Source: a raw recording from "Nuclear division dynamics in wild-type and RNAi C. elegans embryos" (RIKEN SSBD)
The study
A collection of 3D time-lapse recordings of early C. elegans embryos, either wild type or with one gene silenced by RNAi, made to measure nuclear division dynamics. This is one recording of many and was not selected for a particular event.

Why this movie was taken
It is one of the wild-type (N2) recordings, with no gene silenced; no stimulus or treatment is described. Imaging is label-free DIC, so there are no fluorescent markers and grey levels reflect optical contrast. The six panels (three across, two down) are six focal planes of the same embryo, 3.5 µm apart, in reading order; a nucleus can pass from one panel to the next, and depths between planes are not shown. Scale is 0.158 µm per pixel, so each 400-pixel panel is about 63 µm wide. There are 180 frames, 40 s apart, from 0 to 119.3 min; time zero is the start of recording, and time since fertilisation is not recorded. Anterior is not marked. Each frame was shrunk and divided by its median brightness, so overall brightness changes over time are not meaningful. Ten frames are missing and appear black.

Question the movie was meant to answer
When and where do nuclei divide in an unperturbed early embryo, and how do their number, position and timing change during the recording?

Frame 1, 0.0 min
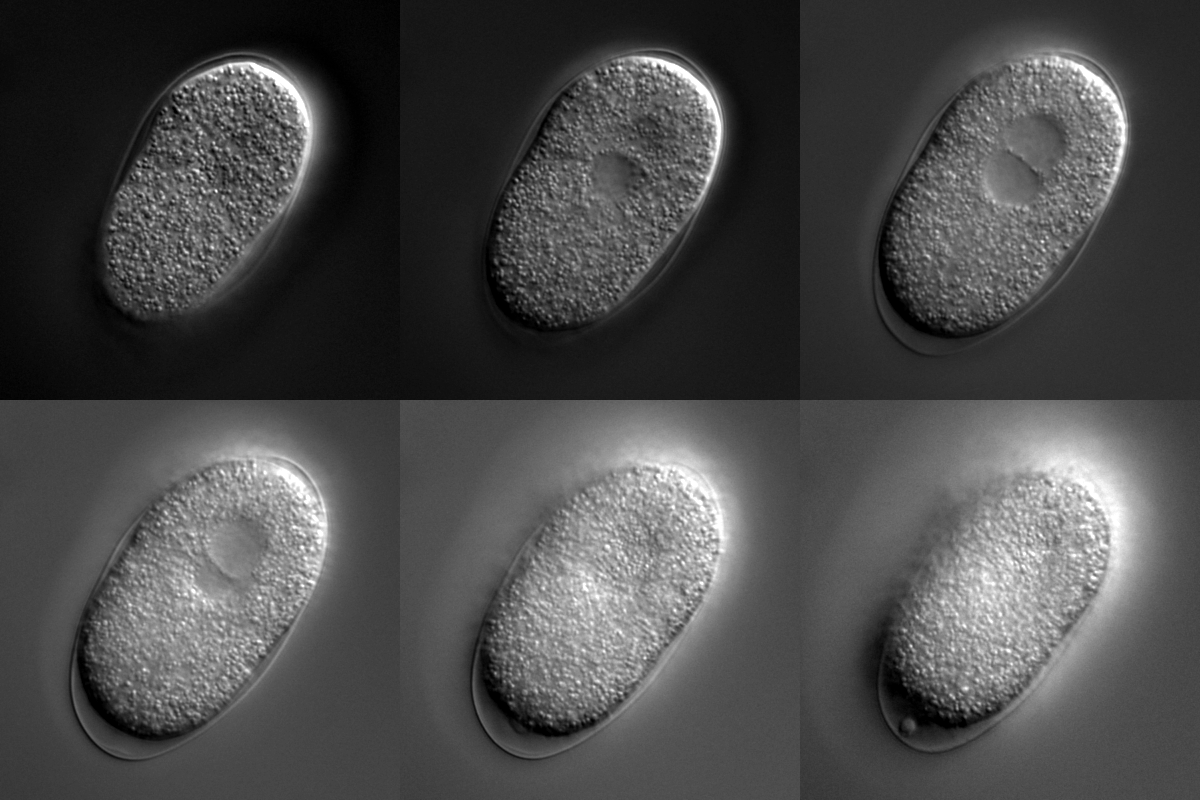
This is a one-cell *C. elegans* embryo inside its eggshell, its cytoplasm packed with yolk granules and other organelles that scatter light. Nuclei exclude these granules, so they appear as smooth discs without any label. After fertilisation, the oocyte and sperm pronuclei grow and are brought together by microtubules and dynein. In other work, the joined pair then moves to the cell centre and rotates with its centrosomes onto the long axis. PAR polarity proteins then bias cortical pulling on the spindle, so the first division yields a larger anterior AB and a smaller posterior P1, which later divide at different times. With no gene silenced, this recording provides a baseline for the timing and position of those divisions.

The zygote is now at pronuclear meeting, before the first mitosis: two pronuclei of similar size, each roughly 9–10 µm across, are pressed together along a sharp boundary, and no furrow divides the cytoplasm. The pair is tilted in depth, one pronucleus extending into the plane before their shared plane and the other into the plane after. It lies off-centre, toward what is probably the posterior, since the small body under the shell at the opposite end is probably a polar body, usually an anterior landmark. Both outlines remain crisp, suggesting the nuclear envelopes are largely intact.

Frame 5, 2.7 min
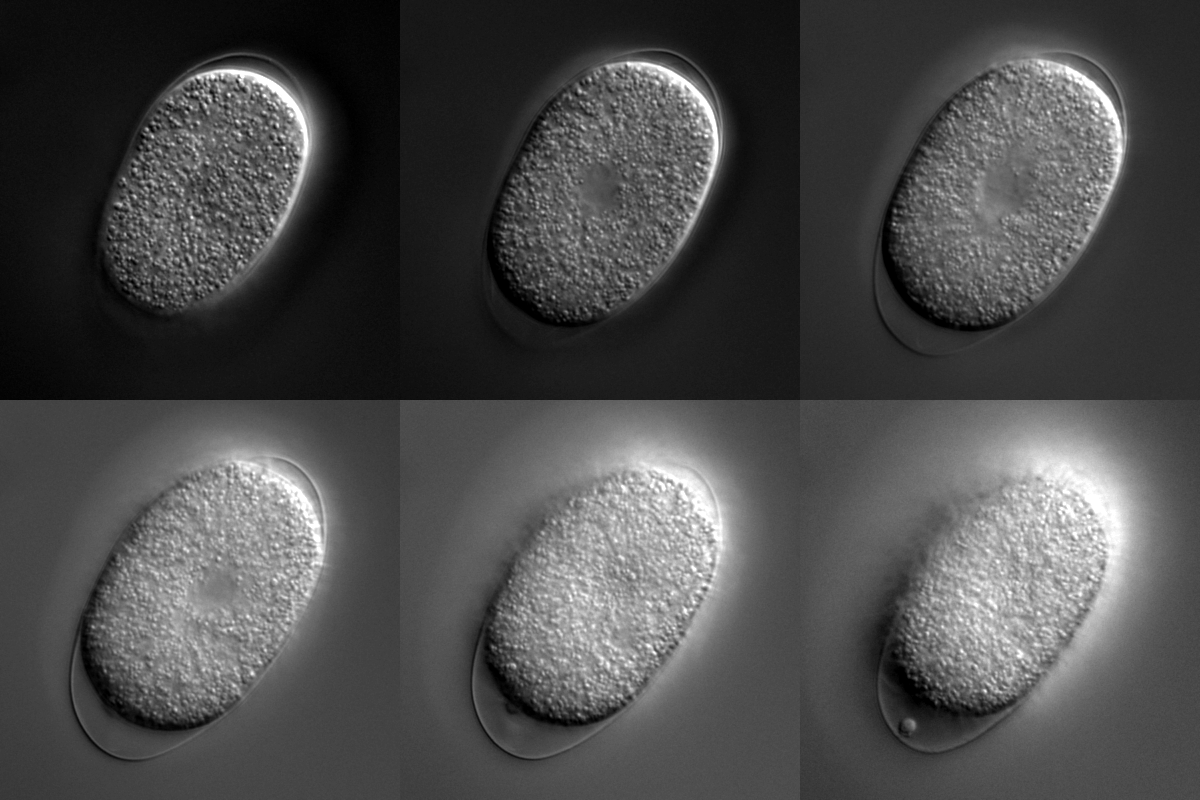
The zygote has carried its pronuclei to the cell centre, turned them and entered mitosis. The joined pair travels roughly 6 µm toward the probable anterior, moving most in the first minute or so. It also turns until the line joining the pronuclei runs across the long axis. Since centrosomes normally sit at the edge of the pronuclear interface, this fits dynein pulling on astral microtubules to bring them onto the long axis.

The boundary between the pronuclei fades by 2.0 min, and by 2.7 min their crisp outlines have gone. This indicates nuclear envelope breakdown, leaving a smaller clear zone elongated along the axis, probably the forming spindle. Radial rows of granules around it suggest growing asters; chromosomes are not resolved.

The cell also shortens and withdraws from the shell at both ends, probably through rising cortical actomyosin tension as it rounds for mitosis. No cleavage furrow has formed.

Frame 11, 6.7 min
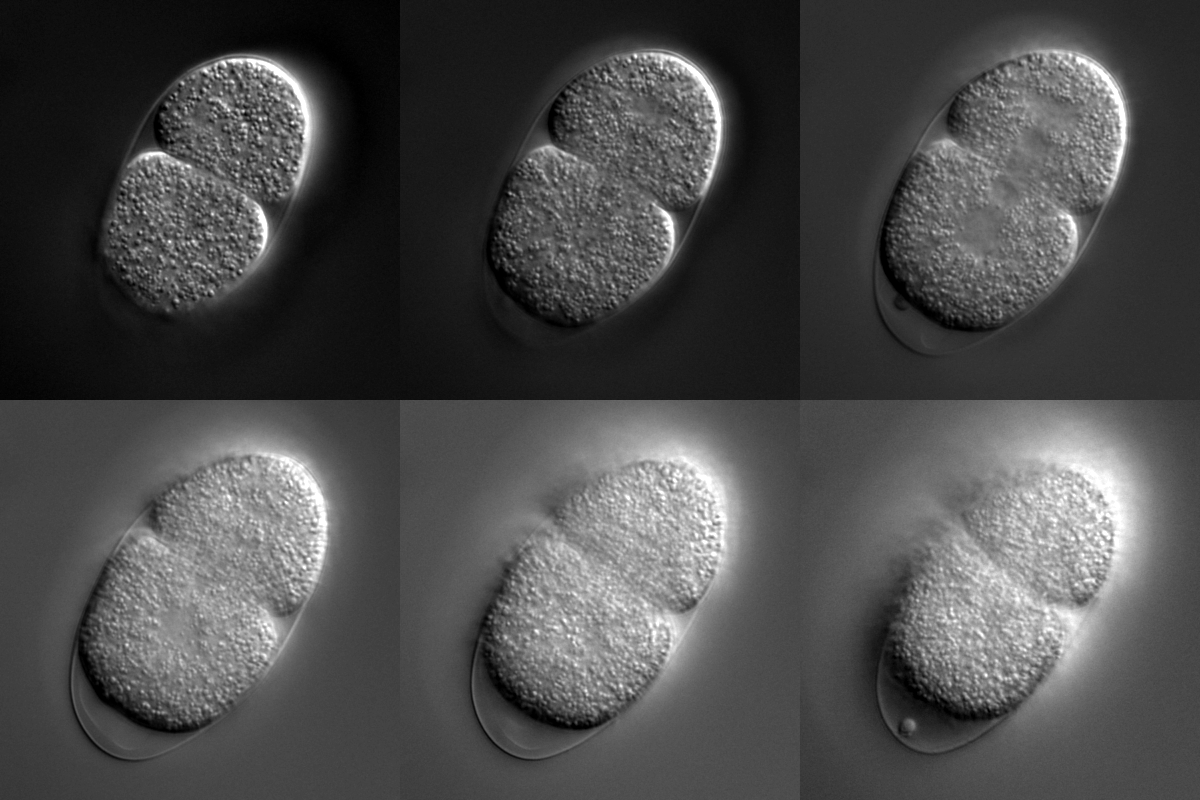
The zygote has gone through anaphase and is finishing its first, unequal cleavage. Through 4.7 min it is still uncleaved, with its spindle hard to resolve; by 5.3 min a furrow dents it, more deeply on one flank, and by 6.0 min cuts deeply from both sides. In other work, microtubules from the asters and spindle midzone place active RhoA at the equator, where an actomyosin ring contracts. The outer planes now show a complete boundary, but the central plane still seems to have a cytoplasmic bridge, where the spindle midzone probably remains.

The furrow lies about 54% of the way from the polar-body end, leaving a larger cell there. This supports the proposed anterior: the larger cell is AB, the smaller P1. Probably, PAR-biased dynein pulling shifted the spindle posteriorly. AB's clear zone is round, P1's flattened across the axis, as centrosomes pulled apart by cortical forces often are; reformed nuclei are not distinct yet. The elongating embryo also closes its posterior gap with the shell.

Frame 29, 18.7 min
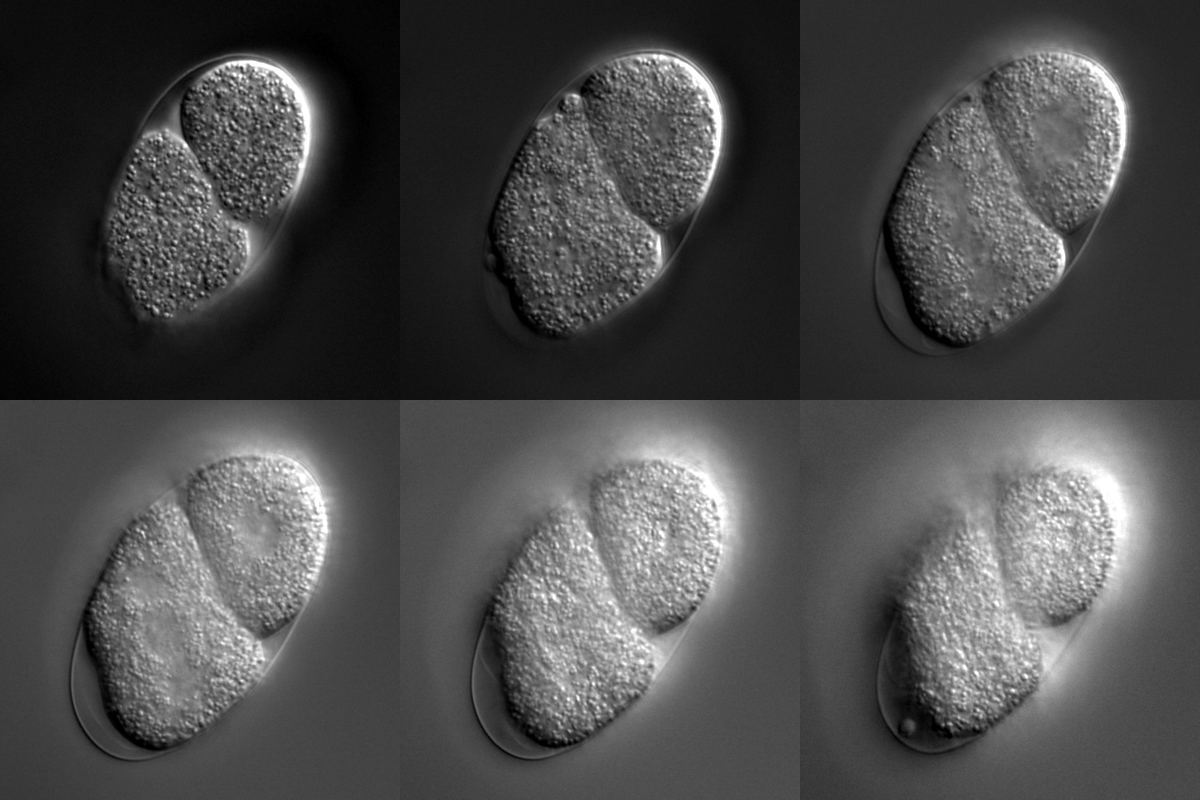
The embryo has completed one interphase and started its second round of mitosis, with AB ahead of P1. By 8.7 min the first cleavage is complete and smooth clear zones, probably reforming nuclei, lie in both daughters. By 10.7 min both nuclei are distinct; they round up and swell, probably by importing protein, and move toward their cell centres.

AB's nucleus loses its crisp outline by 16.7 min, while P1's stays sharply bounded at about 9–10 µm. P1's outline blurs only by 18.7 min, suggesting it too is entering mitosis. Other work attributes this delay to PAR-dependent enrichment of PLK-1 and CDC-25 in AB and stronger checkpoint activity in P1.

At 18.7 min AB is probably in anaphase: it stretches obliquely, with clear zones toward opposite ends, but no definite furrow. Its spindle likely began transverse and skewed within the confining shell, tilting the boundary and displacing P1. Small surface blebs on AB probably reflect cortical contractility. In normal development, this skew helps set the dorsoventral axis.

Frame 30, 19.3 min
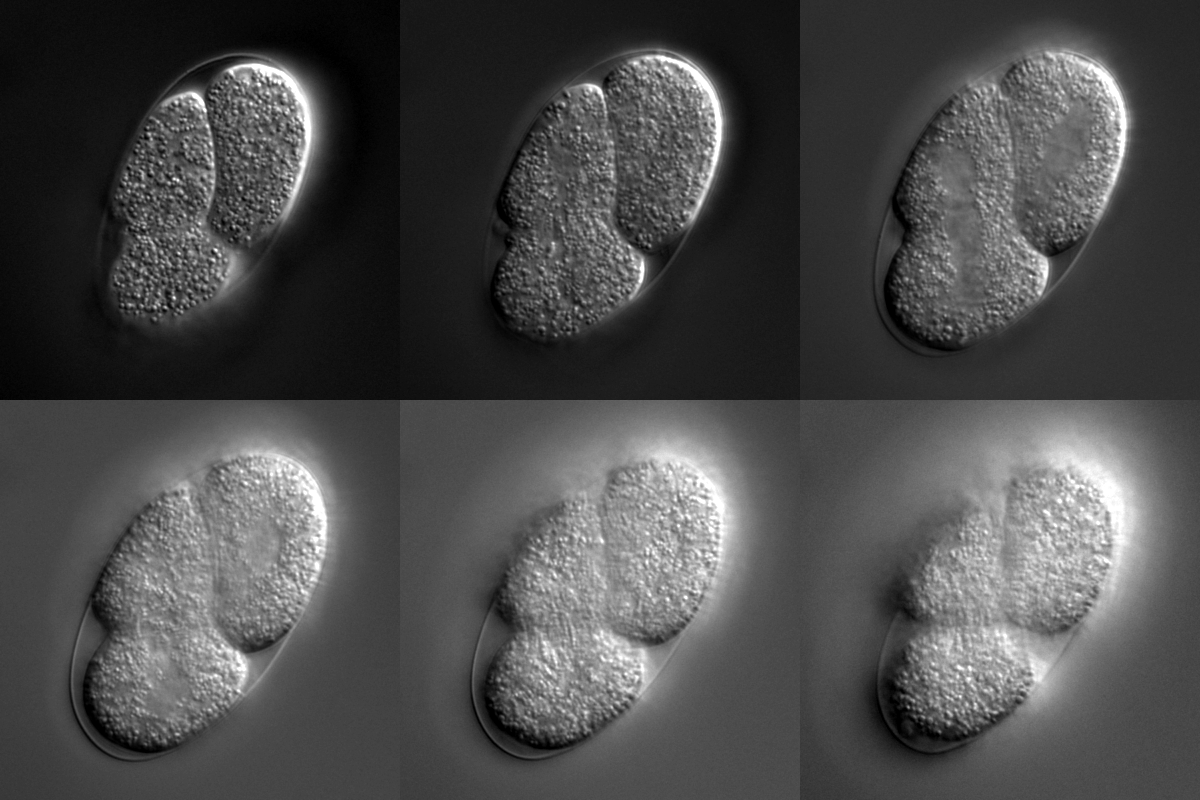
AB has begun cytokinesis, and its elongating spindle is reshaping the whole embryo. Within 40 s a furrow indents AB from both flanks. In the deepest plane a boundary already seems to cross the cell, while the middle planes keep a broad cytoplasmic bridge. A clear strip runs through that bridge, probably the spindle midzone between separating chromosomes, which supports the earlier reading of anaphase. Cutting seems deeper toward one face, as expected if the actomyosin ring closes unevenly.

The daughter left at the polar-body end is probably the future ABa. The other pushes toward the posterior along P1's flank and is probably the future ABp, whose side becomes dorsal. As it advances, the AB–P1 boundary swings closer to the embryo's long axis, and P1, confined by the shell, becomes narrower and longer.

P1's clear zone has changed from round to elongated along that cell's length, without a crisp outline. Its envelope has therefore probably broken down and a spindle is forming, still behind AB.

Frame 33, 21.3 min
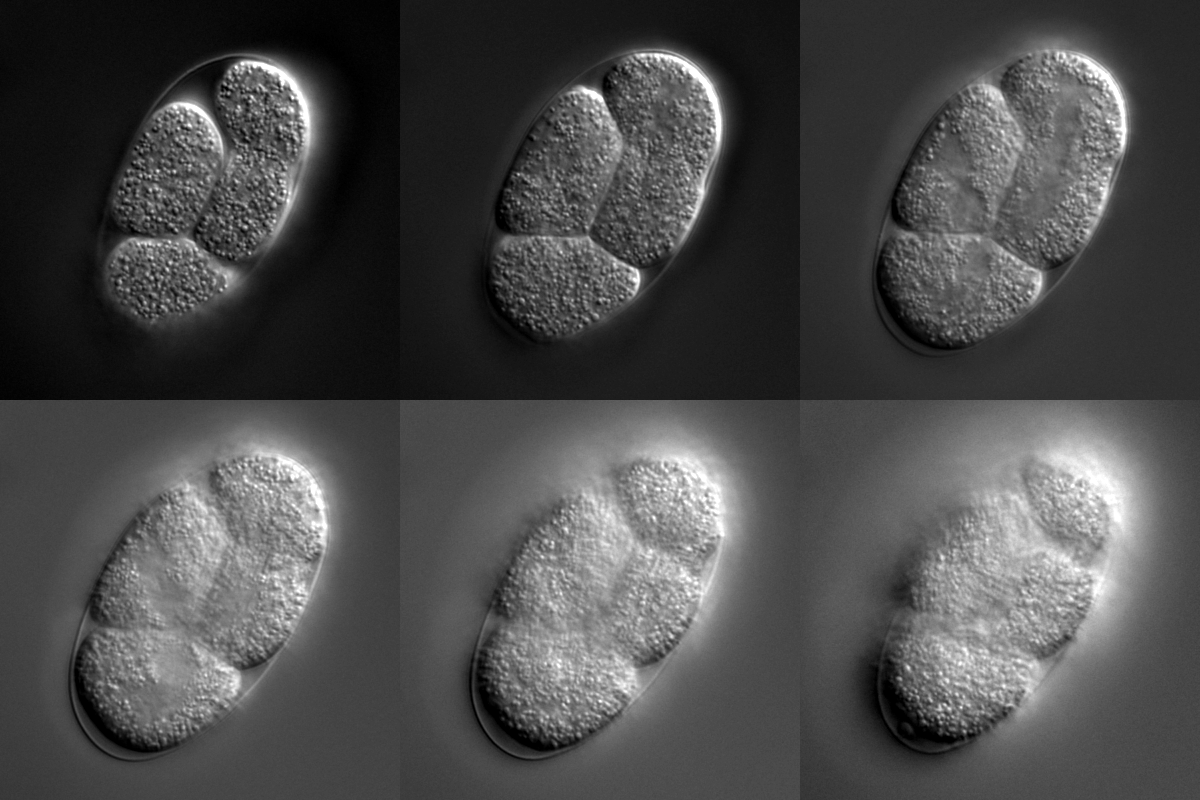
P1 has now entered anaphase and cytokinesis, about two minutes behind AB, so the embryo is nearing the four-cell stage. P1's clear zone lengthens into a strip along the cell by 20.7 min, as expected if its spindle is pushing and pulling the chromosomes apart. No furrow shows then, but 40 s later one cuts deeply across P1 in the last two planes, while the middle planes keep a broad bridge containing the clear strip. The ring therefore seems to close unevenly here too.

P1's end beside ABa is probably becoming EMS, and the smaller, posterior part P2, consistent with another PAR-biased division.

AB finishes cutting across most planes between 20.0 and 20.7 min. Its daughters' rounded notch then becomes a flat contact, probably through cadherin adhesion and confinement by the shell. ABp's edge bends to a corner pointing into P1's furrow. This arrangement lets future P2 touch ABp but not ABa, the contact through which, in other work, Delta-like APX-1 on P2 activates Notch in ABp.

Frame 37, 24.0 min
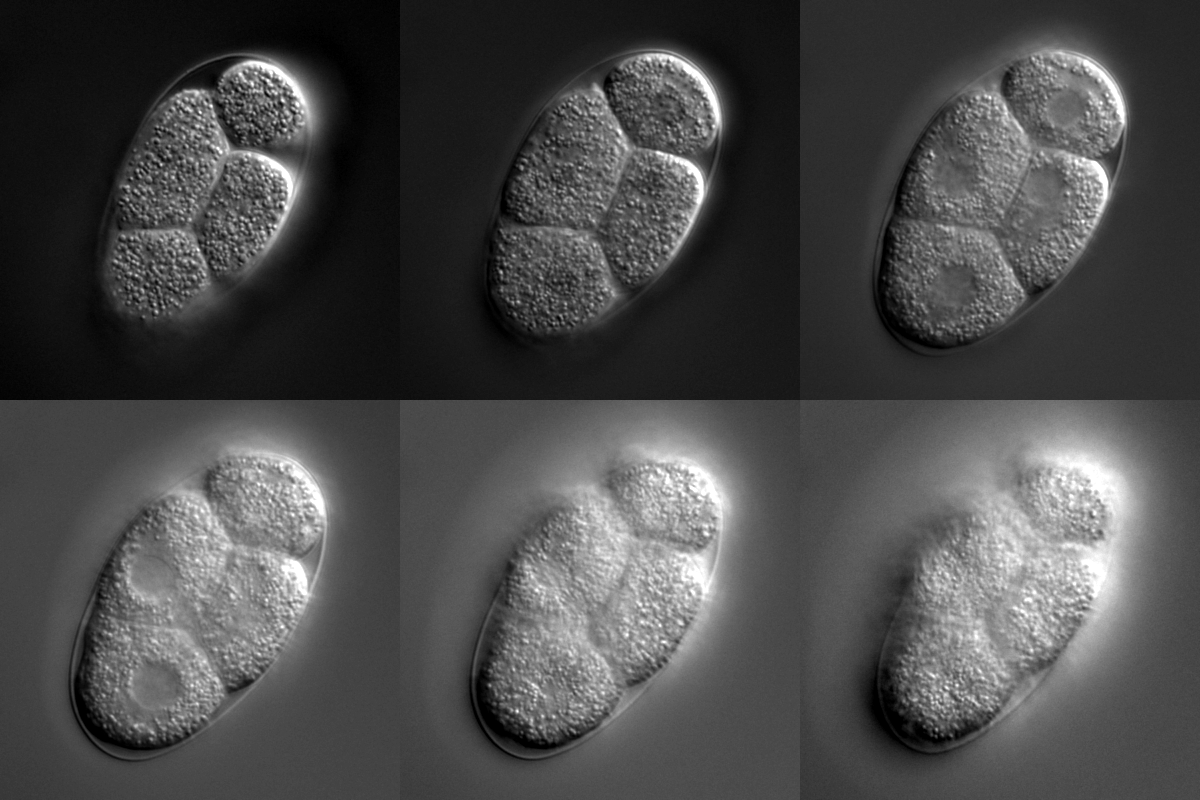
The embryo has reached the four-cell stage, and its cells are leaving mitosis and rebuilding nuclei. P1's furrow divides it across most planes by 22.0 min. The daughters, EMS beside ABa and the smaller P2 at the posterior, first look rounded, then flatten together, with a notch left at the shell. This supports the unequal division inferred earlier.

AB's daughters keep their lead: ABa has a distinct nucleus by 22.7 min and ABp a fainter one, whereas P2's is clear only at 24.0 min and EMS's clear zone remains poorly bounded. Granule-free discs growing from small clear patches fit envelope reassembly around decondensing chromosomes, followed by nuclear import.

As cortical tension probably relaxes after cytokinesis, adhesion and shell confinement pack the cells into a rhombus. EMS slides along ABa, lengthening their contact, while ABp extends posteriorly along P2. ABp touches P2, but ABa does not, so the contact needed for APX-1–Notch signalling is in place; signalling itself is not visible.

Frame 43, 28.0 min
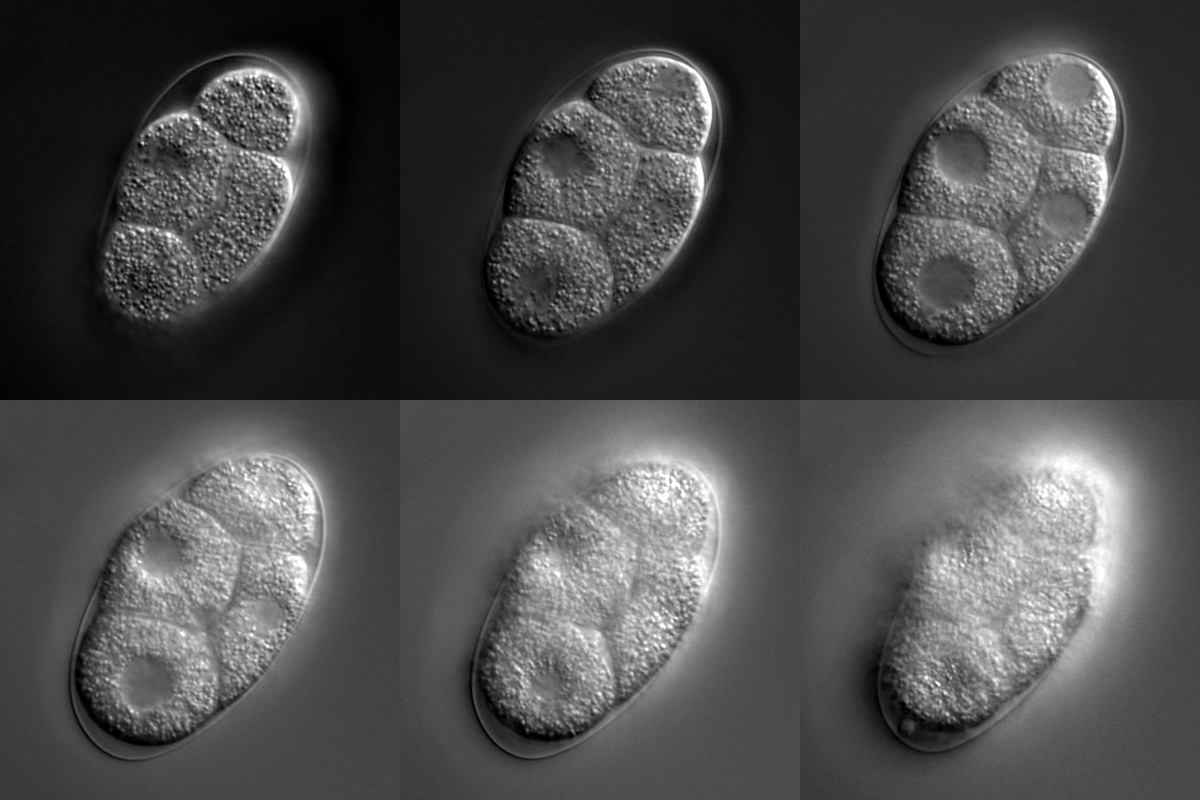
The embryo is in four-cell interphase, with the AB daughters probably nearing mitosis. All four nuclei are now distinct, including EMS's, which becomes well bounded after 24.7 min. ABa's and ABp's nuclei have swollen to about 9 µm from roughly 7 µm, while EMS's and P2's are smaller at about 7–8 µm, so the AB daughters keep their lead. This growth fits continued nuclear import, probably alongside DNA replication. The crisp outlines suggest that no envelope has broken down.

ABa and ABp also round up, as expected if their cortical tension rises before mitosis: ABa bulges into its neighbours, and ABp withdraws from the posterior shell. P2 spreads along ABp's retreating edge, while EMS flattens between the AB cells and the shell. ABp and P2 keep a broad contact, preserving the route for Notch signalling.

Radial granule rows in planes on either side of ABa's nucleus may mark asters separated in depth, consistent with a spindle forming across the embryo's left–right axis.

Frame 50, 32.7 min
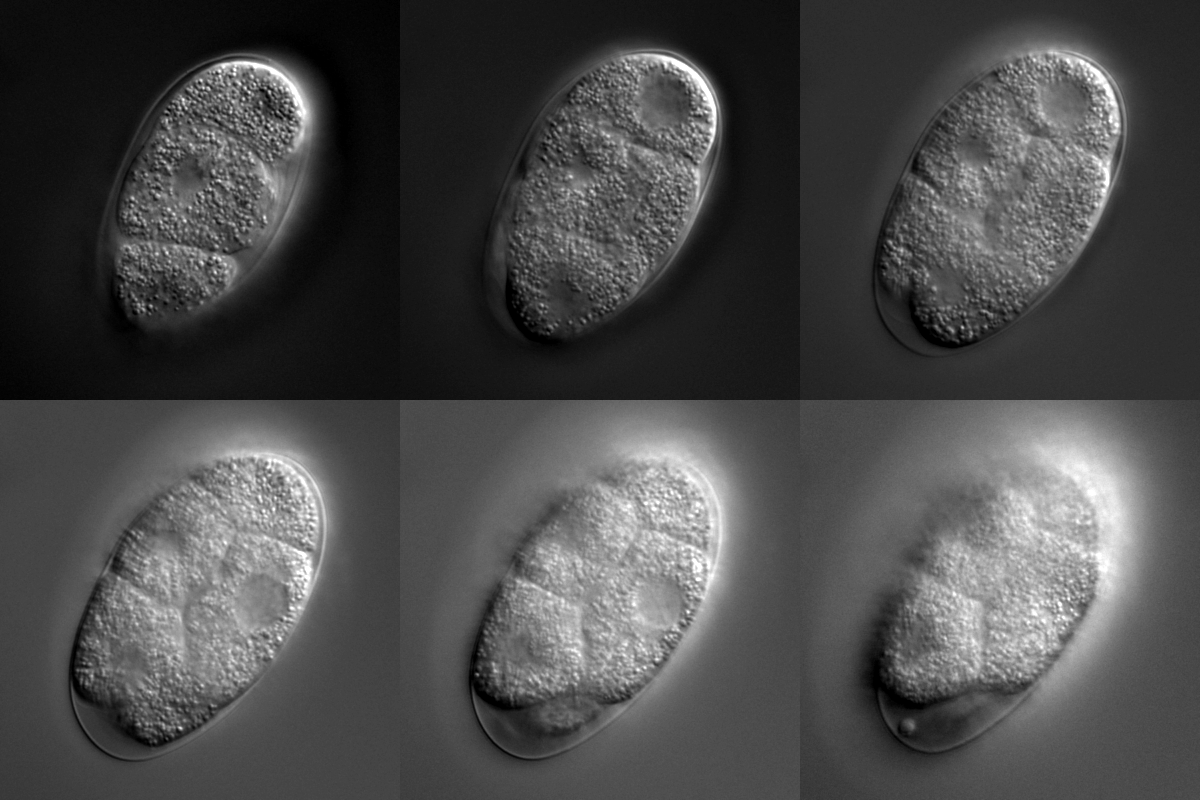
ABa and ABp have divided their nuclei and are cleaving nearly together, while EMS and P2 remain in interphase. The AB nuclei shrink and blur by 29.3 min and are gone by 31.3 min, indicating envelope breakdown. Small clear patches ringed by radial granules then lie in separate focal planes, probably spindle poles viewed nearly end-on. This supports spindles set mainly across the left–right axis; the cuts therefore run close to the image plane, and completion is hard to judge.

From 32.0 min ABa's two halves diverge: one reaches toward the anterior tip, while the one in the last planes shifts back, leaving a gap under the shell, and a notch separates them. This fits the chiral skew that, in other work, depends on actomyosin flows and sets left–right asymmetry; the leading daughter is probably ABal.

One ABp daughter spreads over EMS in the first plane. EMS's nucleus moves into later planes and P2's into earlier ones, suggesting the whole embryo is also turning within its shell. Both nuclei stay bounded and enlarge slightly, so their divisions still lie ahead.

